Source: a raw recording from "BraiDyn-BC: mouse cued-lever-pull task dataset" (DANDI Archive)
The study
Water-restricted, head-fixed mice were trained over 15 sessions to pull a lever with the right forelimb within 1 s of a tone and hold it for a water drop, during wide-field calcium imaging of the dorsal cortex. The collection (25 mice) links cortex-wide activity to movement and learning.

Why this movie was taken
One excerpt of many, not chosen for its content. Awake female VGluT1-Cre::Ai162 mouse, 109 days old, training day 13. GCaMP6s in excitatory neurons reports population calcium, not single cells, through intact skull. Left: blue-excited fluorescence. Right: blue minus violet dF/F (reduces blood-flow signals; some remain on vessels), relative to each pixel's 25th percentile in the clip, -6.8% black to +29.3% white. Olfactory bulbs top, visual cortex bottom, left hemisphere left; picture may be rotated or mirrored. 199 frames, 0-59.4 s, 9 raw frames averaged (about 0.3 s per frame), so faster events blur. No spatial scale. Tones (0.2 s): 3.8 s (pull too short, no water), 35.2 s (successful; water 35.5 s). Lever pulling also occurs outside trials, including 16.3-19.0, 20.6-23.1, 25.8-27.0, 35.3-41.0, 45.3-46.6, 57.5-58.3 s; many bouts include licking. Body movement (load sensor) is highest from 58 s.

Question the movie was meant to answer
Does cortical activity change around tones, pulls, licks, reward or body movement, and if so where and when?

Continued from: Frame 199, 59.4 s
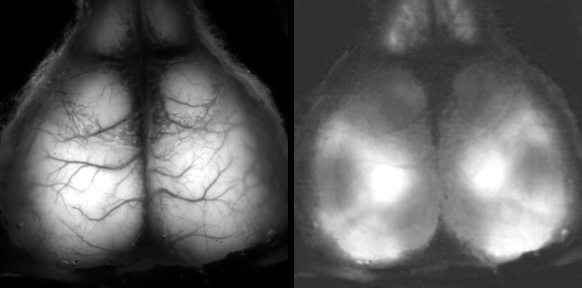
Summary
Excitatory neurons of the dorsal cortex repeatedly fire together across both hemispheres, then fall quiet, probably coordinated by callosal, thalamic and neuromodulatory input. GCaMP6s reports this as population calcium, smoothed by slow decay and 0.3 s averaging. Waves often began in frontal motor cortex, with or before retrosplenial and lateral somatosensory cortex, then shifted to central somatosensory bands and visual cortex (6.0-7.8, 9.0-10.2 and 11.7-13.8 s). Deep lulls separated many of them (8.4, 15.6, 24.0, 31.2, 52.2 s). The order was not fixed: posterior cortex rebounded without a frontal lead at 14.7 s, and a frontal start collapsed at 56.7 s.

Most waves came with a pull, including brief ones at 6.4, 9.9, 12.7, 28.5, 30.1, 31.7, 49.3 and 51.0 s. The clearest without one were at 1.5-3.3 s and 33.0-34.8 s. A somatosensory-visual pattern held from 35.7 s through most of the long pull bout, while body movement was raised. The strongest body movement, at the end, accompanied the most intense central and visual activity, still high at 59.4 s.

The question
Yes for movement, unresolved for tone and reward. The limb part of the central bands rose within about 1 s of the start of all 17 pull bouts, by about 12 percentage points on average, more than at shifted times; the pull at 42.3 s, with little body movement, gave the least clear rise. The foci are bilateral, stronger on the left (opposite the pulling limb) in some bouts (4.5, 21.3, 26.4 s) but not others. Frontal cortex rose 0.6-1 s before the pulls at 9.9, 12.7, 25.8 and 53.4 s, so feedback from those pulls did not start it; before several brief pulls no lead is resolved. In other mice, cortical activity predicts self-initiated lever pulls seconds ahead (PMC9671502). Body movement has the clearest association: central and visual activity followed its 2 s averages (rank correlation about 0.8), frontal activity hardly did (about 0.1). The central link recurred in two earlier sessions of this mouse and one of another mouse. No distinct tone response can be isolated: the first tone met a fading wave, the second a cortex-wide one already shrinking. Licking and reward cannot be separated from movement; anterolateral activity at 41.7 s came over 4 s after the last lick contact.

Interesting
1. Frontal and central-visual populations often alternate, and only the latter track body movement. Frontal activity may prepare or precede movement, while central activity reports it; an internal cycle could also time both. I am confident of the sequence and the correlation, unsure of cause. Test it across sessions with pupil and face video, then silence frontal cortex before pulls to see whether later phases survive.

2. Probable whisker cortex dims, at least relative to neighbouring face, trunk and visual areas (27.3, 41.7, 59.4 s), and falls below reference only around 27.6 and 41.7-42.0 s among these. This could mean less whisking input or active inhibition. I am confident of the contrast, moderately of the area. Map whisker cortex by deflection, film whisking, and image inhibitory neurons.

3. The olfactory bulbs usually brighten with the late phase, sometimes outlast cortex (5.7, 47.1 s), and follow body movement almost as closely as the central bands. Sniffing or arousal could link them to movement, but residual blood signal is possible. Confidence in a neural origin is low. Record respiration, and compare with a calcium-insensitive fluorophore.

